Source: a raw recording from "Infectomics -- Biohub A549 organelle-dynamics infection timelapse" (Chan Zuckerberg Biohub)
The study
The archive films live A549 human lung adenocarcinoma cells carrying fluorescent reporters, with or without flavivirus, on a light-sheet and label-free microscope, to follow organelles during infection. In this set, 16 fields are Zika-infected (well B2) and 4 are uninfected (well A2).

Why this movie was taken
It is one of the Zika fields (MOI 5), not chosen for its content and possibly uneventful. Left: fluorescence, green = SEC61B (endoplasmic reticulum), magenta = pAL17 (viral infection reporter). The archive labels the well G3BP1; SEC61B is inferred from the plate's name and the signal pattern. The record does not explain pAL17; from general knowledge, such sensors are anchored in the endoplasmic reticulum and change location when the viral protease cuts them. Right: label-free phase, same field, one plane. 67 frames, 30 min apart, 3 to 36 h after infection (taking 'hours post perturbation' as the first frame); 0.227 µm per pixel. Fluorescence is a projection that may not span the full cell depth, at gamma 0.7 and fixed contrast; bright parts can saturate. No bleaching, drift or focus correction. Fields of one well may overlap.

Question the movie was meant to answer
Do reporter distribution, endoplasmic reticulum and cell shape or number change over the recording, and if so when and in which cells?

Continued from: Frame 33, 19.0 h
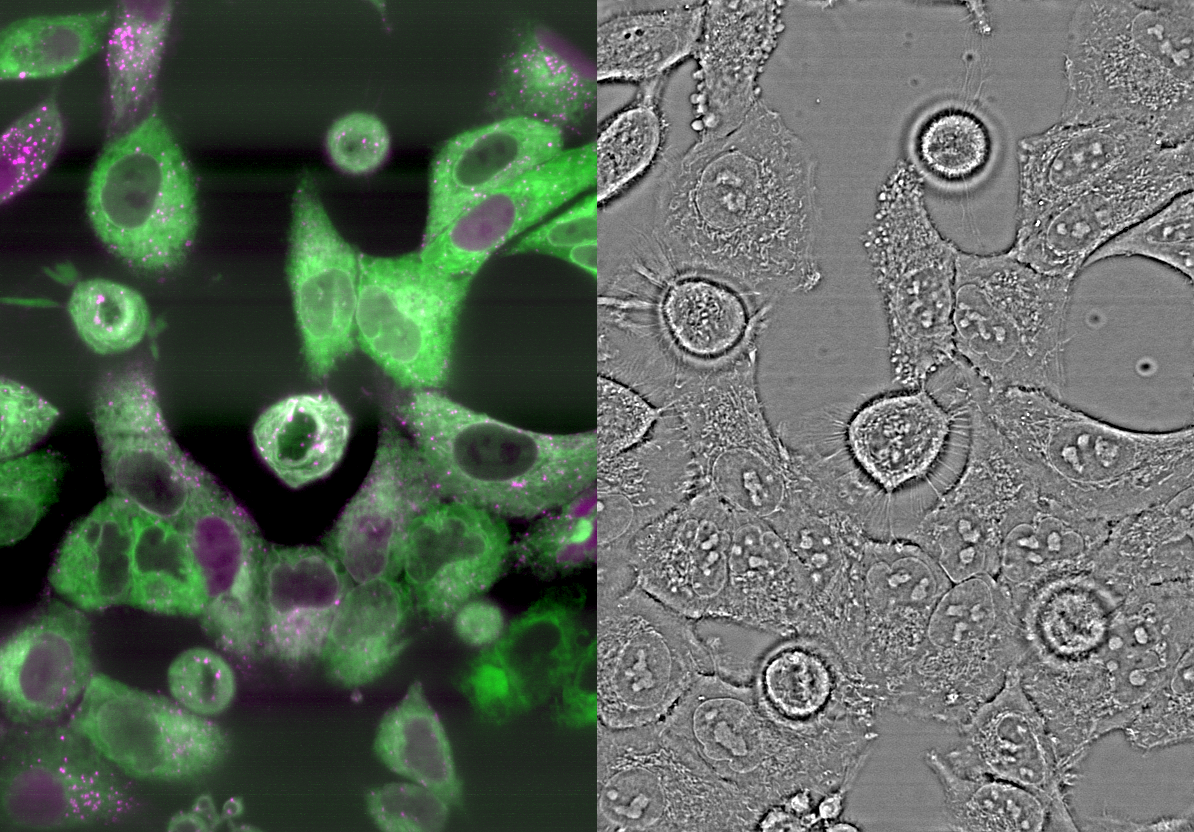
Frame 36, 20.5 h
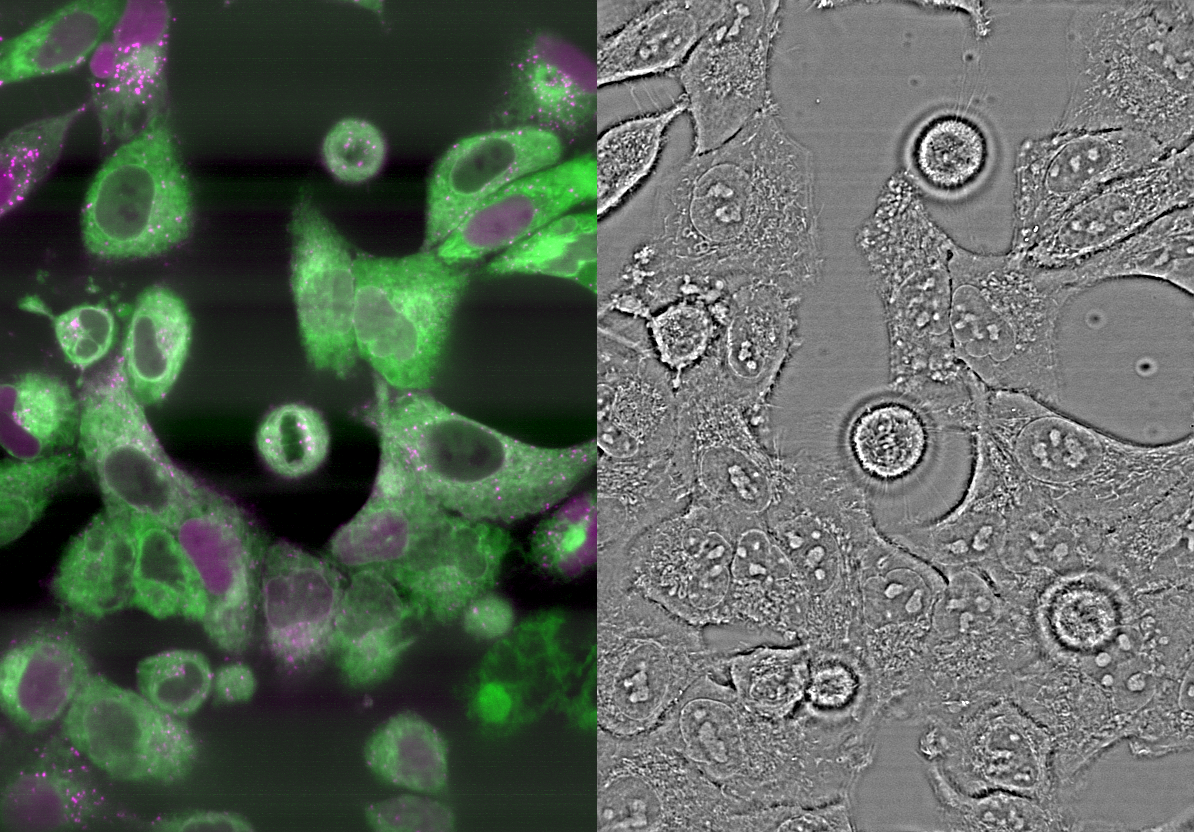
Mitotic exit is delayed rather than blocked in several of these cells. The left rounded cell splits into two blebbing daughters by 19.5 h, about 2.5 h after rounding. By 20.5 h SEC61B outlines one smooth nucleus in the right daughter but several compartments in the small left one, probably from missegregation or uneven envelope closure. The spindle-shaped lower cell pinches into two similar bodies at 19.5 h; from 20.0 h one flattens slightly and rebuilds an envelope while the other stays small and round on its flank, so cytokinesis may not be complete. The central cell holds a metaphase-like bar at 20.5 h, and the two long arrests persist, at about 8.5 and 5.5 h. The bottom-edge blebs give way to a flattened, nucleated cell, so this was probably blebbing during mitotic exit, not apoptosis.

pAL17 keeps rising in the elongated nucleus, by about 70% between 19.0 and 20.5 h, as the nucleus bends around dense ER. The nucleus of the tapered central cell, descended from the upper daughter of the 4.5 h division, starts to gain signal from about 20 h. Other pAL17-rich nuclei at the field edges also lie against compact ER patches, a pairing that favours infection-linked remodelling, although movement into view prevents timing their onset.

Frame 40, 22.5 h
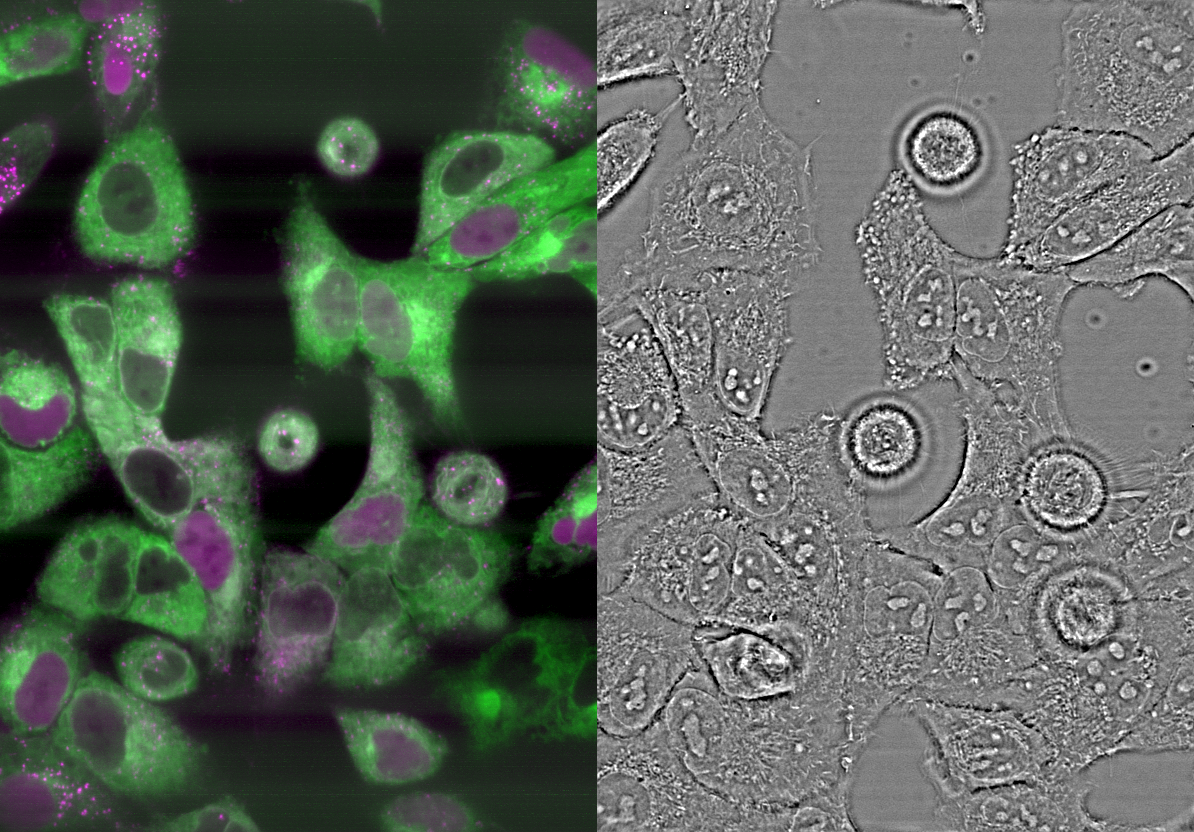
Nuclear pAL17 is now rising in more cells, making viral protease activity more likely. The nucleus of the tapered central cell gains signal through 22.5 h while its ER stays bright, and a lower-left nucleus is also pAL17-rich, having brightened gradually. In the left-edge cell, dense SEC61B-marked ER sits in the hollow of a cup-shaped, pAL17-rich nucleus; at the right edge, a similar nucleus looks lobed against bright ER. Replication-site membranes could be pressing on these nuclei, though SEC61B cannot identify viral membrane.

Mitotic entry continues: the large spread cell loses its smooth envelope by 21.5 h, its ER forms coarse strands, and it is round by 22.0 h. The central cell's bar gives way to a small central zone, perhaps because the plate rotated, without division. The two long arrests reach about 10.5 and 7.5 h.

The small left daughter's nuclear compartments largely resolve as it spreads. In the spindle-shaped lower cell, the small round body is still attached at 22.0 h and no longer distinct by 22.5 h, suggesting that the cleavage furrow regressed, though overlap is possible.

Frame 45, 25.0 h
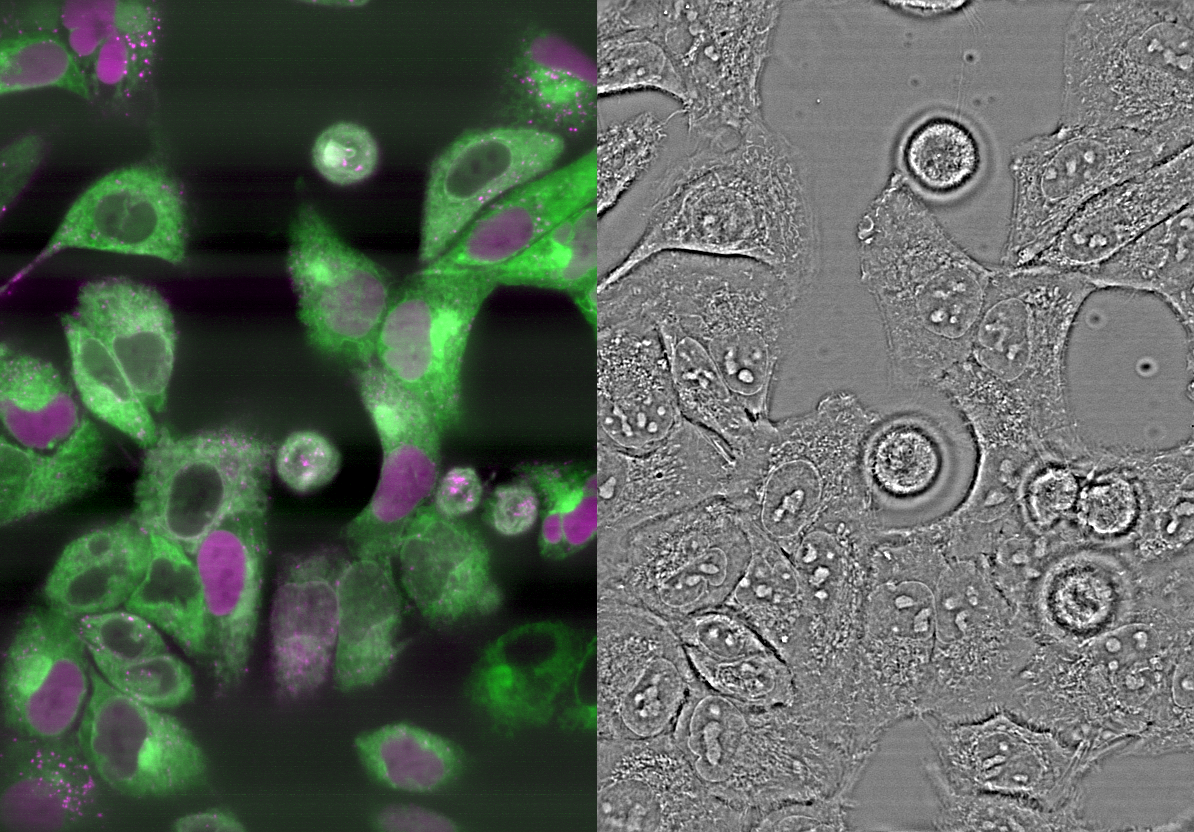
Infection-like changes are spreading to more cells, and now ER remodelling can be seen developing in place. In the tapered central cell, nuclear pAL17 had risen from about 20 h, before SEC61B gathers into a compact patch beside the nucleus at 23.0–23.5 h; the patch brightens through 25.0 h while the nuclear signal roughly holds. The right cell of the pair above builds a dense ER patch from 23.0 h as its nuclear pAL17 rises. A lower-left cell builds a patch over the same hours with almost no nuclear pAL17 gain, so the order is not fixed. Clustered replication membranes probably explain this repeated pattern better than chance compaction, although thickness may contribute; elsewhere, Zika-induced ER clusters begin at many sites from about 16 h and converge beside the nucleus (PMC10754076). Several neighbours keep pAL17-poor nuclei, so the response is uneven.

Division continues: the rounded cell right of the tapered one becomes two touching bodies between 24.5 and 25.0 h, about 3 h after rounding and consistent with late mitotic exit. The upper arrested cell, about 10 h in, loses its clear central zone and gathers bright ER inside; mitotic slippage or degeneration is possible. As the compact lower-left cell flattens, SEC61B outlines two nuclei, suggesting binucleation or overlapping daughters.

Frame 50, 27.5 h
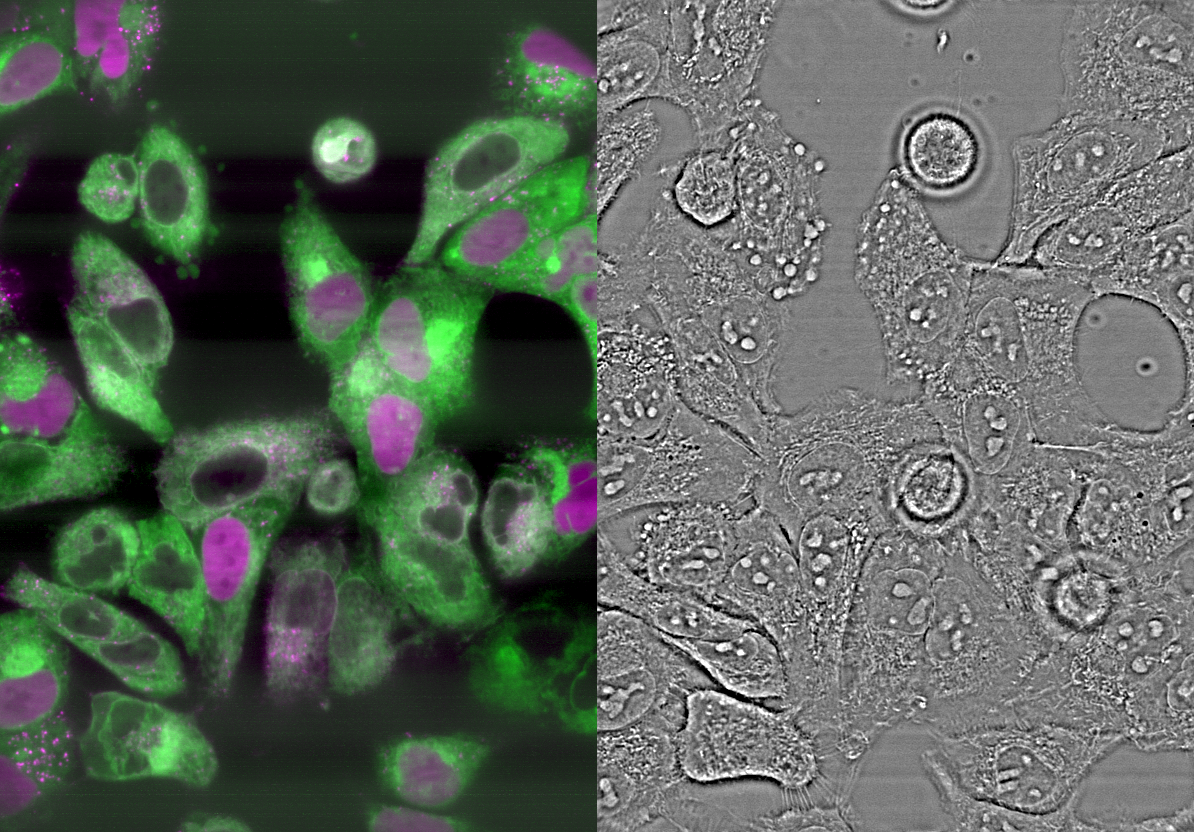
The two programmes now run side by side: cells with little nuclear pAL17 can still divide quickly, while infection-like remodelling strengthens in others. The isolated upper-left cell loses its smooth envelope by 25.5 h, shows a metaphase-like bar at 26.0 h and is two daughters by 27.0 h. The right one spreads around a smooth nucleus, so long arrests are not general and light stress alone explains them less well.

The tapered cell's nuclear pAL17 nearly doubles between 25.0 and 27.5 h. In the left cell of the central pair, nuclear pAL17 deepens and SEC61B condenses into a compact juxtanuclear patch by 27.5 h, probably replication-site clustering. Refractile beads, seen on this cell on and off since 15.0 h, reappear from 27.0 h; they may be blebs or vacuoles, and they predate its infection-like changes.

The touching bodies rebuild envelopes by 26.0 h, confirming division, but the left nucleus is lobed. A lower-left cell with an ER patch contracts and loses its clear nuclear outline at 27.5 h, perhaps entering mitosis. The upper arrested cell's ER consolidates further, favouring degeneration or slippage. The central rounded cell has not divided; its SEC61B outline shrinks while its phase outline hardly changes, so it is probably lifting out of the fluorescence slab rather than losing volume. The suspected binucleate cell elongates with both nuclei together, supporting binucleation.

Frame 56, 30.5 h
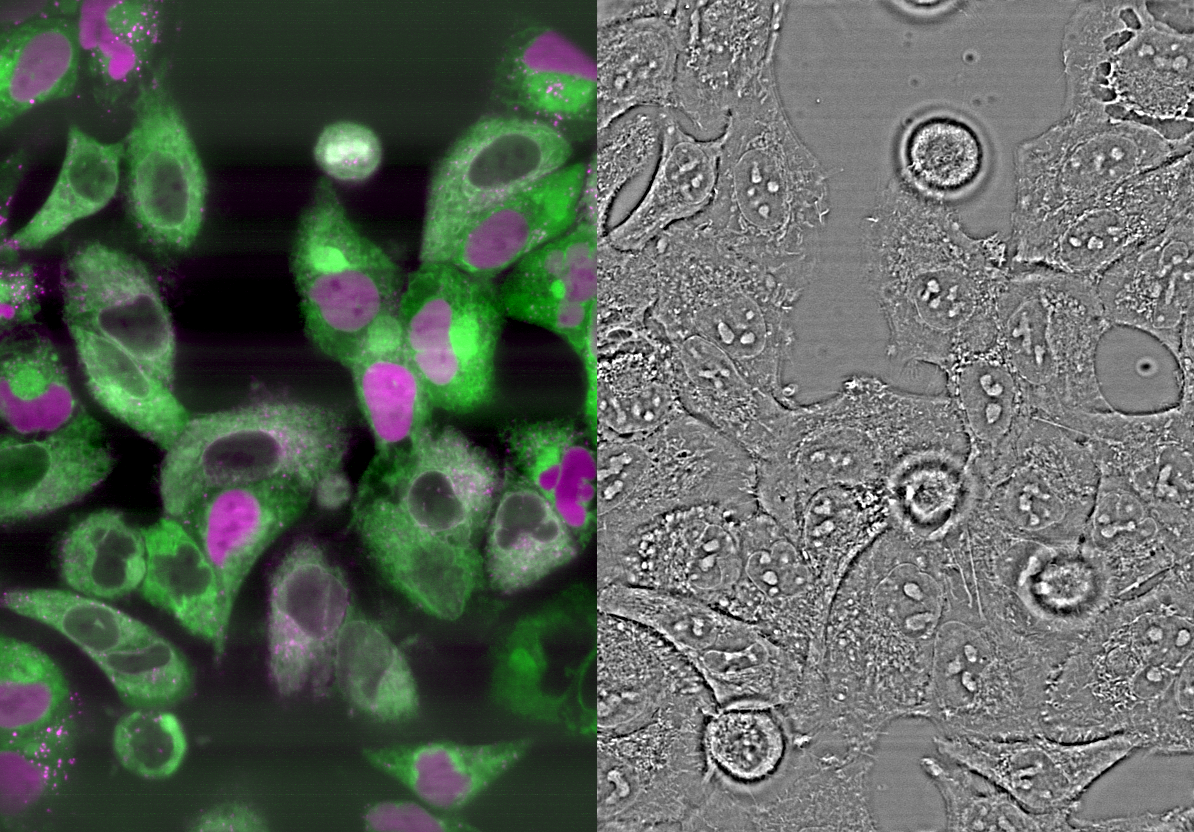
Infected-looking cells are consolidating their changes rather than dying. In the left cell of the central pair, SEC61B tightens into a brighter juxtanuclear patch beside a pAL17-rich nucleus, while its refractile beads fade by 30.0 h and the cell flattens, so these probably were reversible blebs or vesicles rather than an early sign of death. The right nucleus bends into a kidney shape around its ER mass, where crowded replication membranes, or crowding by neighbours, could be pressing on it. The tapered cell's nuclear pAL17 climbs further, while its ER patch fades from its 28.0 h level, so sensor signal and visible ER mass need not move together.

The lower-left cell with an ER patch rounds by 28.0–28.5 h, so such a patch does not prevent mitotic entry. It has not divided by 30.5 h, and its dense ER persists as a peripheral crescent instead of dispersing.

The small upper-left daughter spreads into a polarised shape, and its sister's blebs vanish by 29.0 h, completing a normal exit. A lobed nucleus on the right becomes smoother from 28.5 h. At the upper-right corner, a cell with a pAL17-rich nucleus beside bright ER develops scalloped gaps at its edge from about 29.5 h, through retraction or vacuolation.

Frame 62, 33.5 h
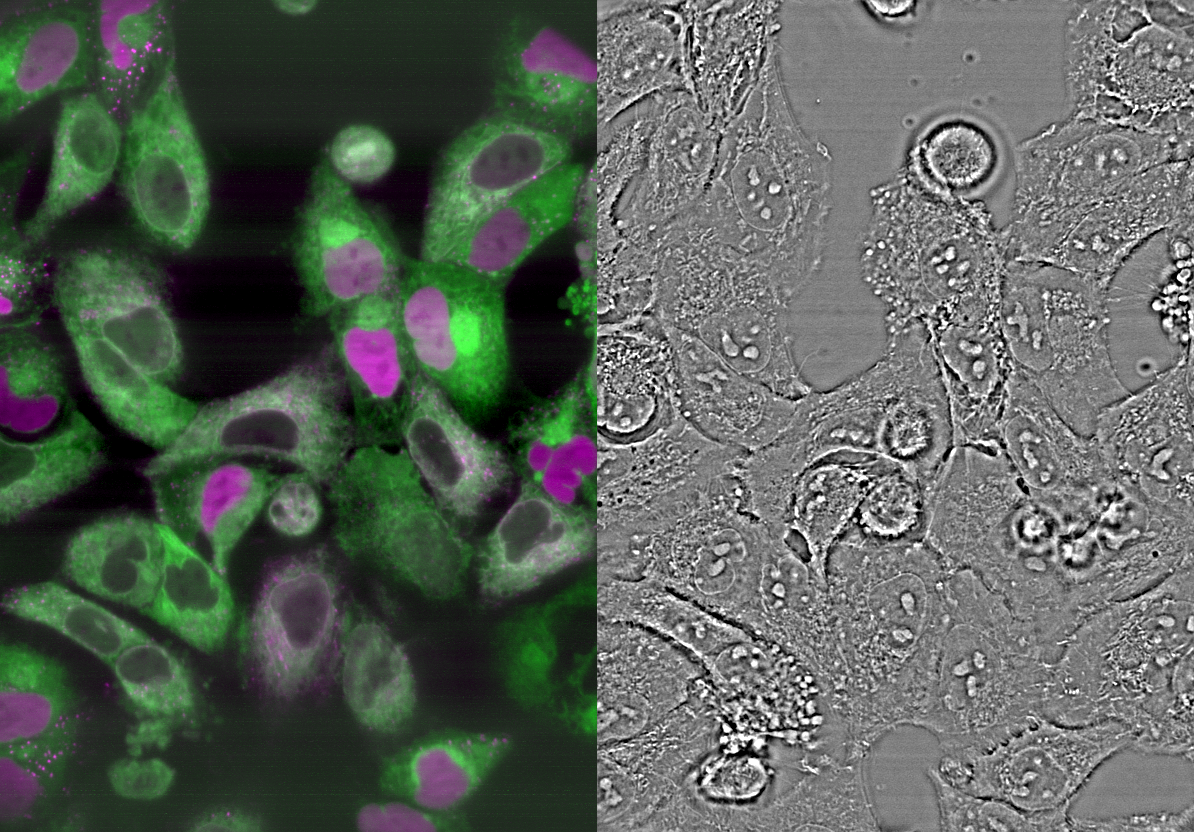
The long mitoses now end, and they end differently. The cell that rounded at 12.0 h breaks into several bodies at 31.0 h, after about 19 h, and stays fragmented, which fits death after prolonged mitotic arrest. The central cell, rounded since 19.0 h, blebs violently at 31.5 h and has separated into two round bodies by 32.0 h. At 33.5 h SEC61B outlines several dark compartments in one of them, probably micronuclei formed as it left mitosis, although vacuoles are possible. The lower-left cell, rounded for about 5 h, loses its ER crescent between 31.0 and 32.0 h and at 33.5 h constricts amid blebs; blebbing cytokinesis and death look alike at this moment.

At the right edge, a cell with a lobed, pAL17-rich nucleus and a compact ER patch contracts by 33.0 h, and SEC61B-positive vesicles and refractile beads replace it by 33.5 h, suggesting a late cytopathic death. Most infected-looking neighbours keep their nuclei and ER masses, so remodelling does not quickly kill. Beads return on the left cell of the central pair. The upper rounded cell persists, its interior ER less concentrated.

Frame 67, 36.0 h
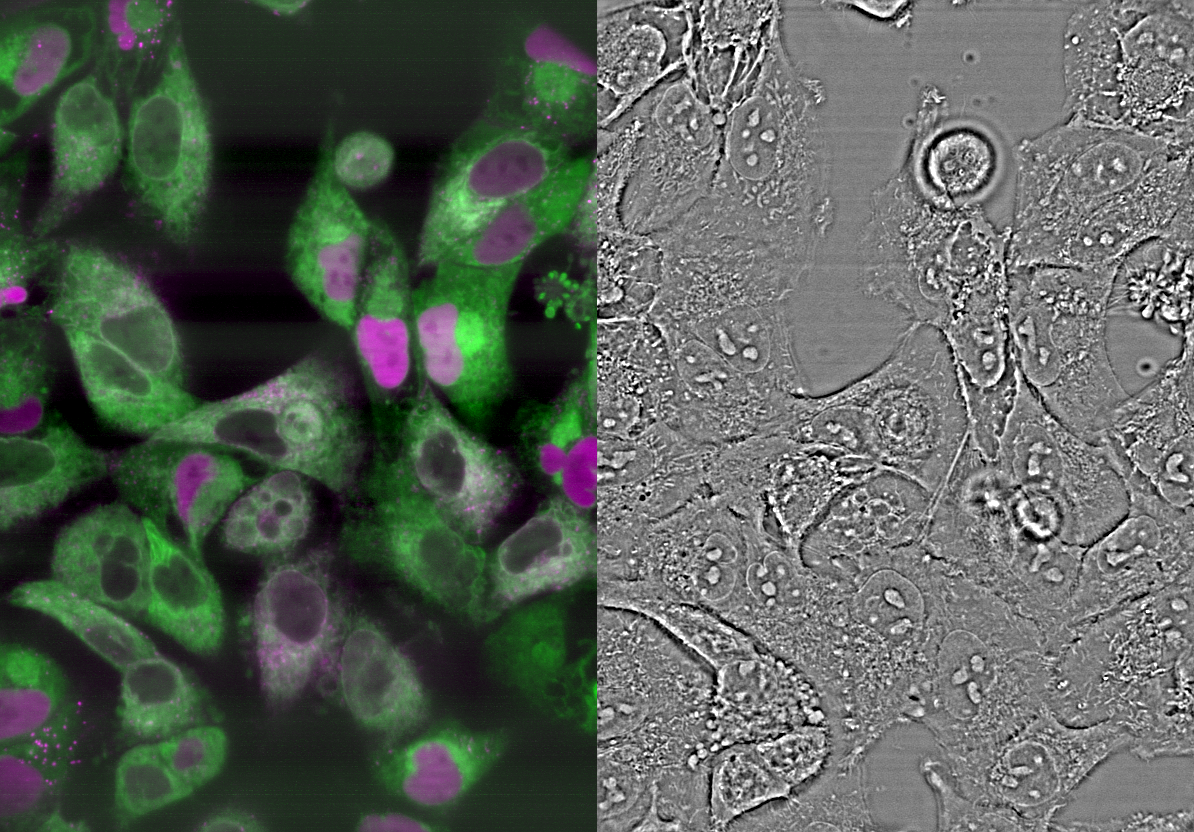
Delayed mitotic exit is confirmed in two cells. The lower-left cell, which carried an ER patch, is two touching bodies by 34.0–34.5 h; both flatten by 36.0 h and SEC61B outlines a nucleus in each, so an infected-looking cell has left mitosis after about 5.5 h, though complete cytokinesis is uncertain. One of the two bodies from the central cell respreads from 34.0 h with several SEC61B-outlined compartments. Its partner comes to lie over or inside the neighbouring cell, where SEC61B shows a ring holding small dark compartments at 35.0 h. Both therefore probably carry micronuclei after missegregation or slippage, and the partner may have been engulfed. The cell that had been rounded since 12.0 h remains as refractile remnants, supporting its death.

The right-edge cell remains vesiculated, supporting its death too. In the left cell of the central pair, the beads fade again and the SEC61B patch loosens as the cell narrows, so this ER mass is not fixed. Nuclear pAL17 is not fixed either: in the elongated nucleus it falls to about half its 31 h level by 36.0 h, while the tapered cell's stays high and the upper nucleus of the upper-right pair begins a modest gain. By 36 h infection-like change is widespread but uneven and mostly nonlethal; the upper rounded cell is still unresolved.

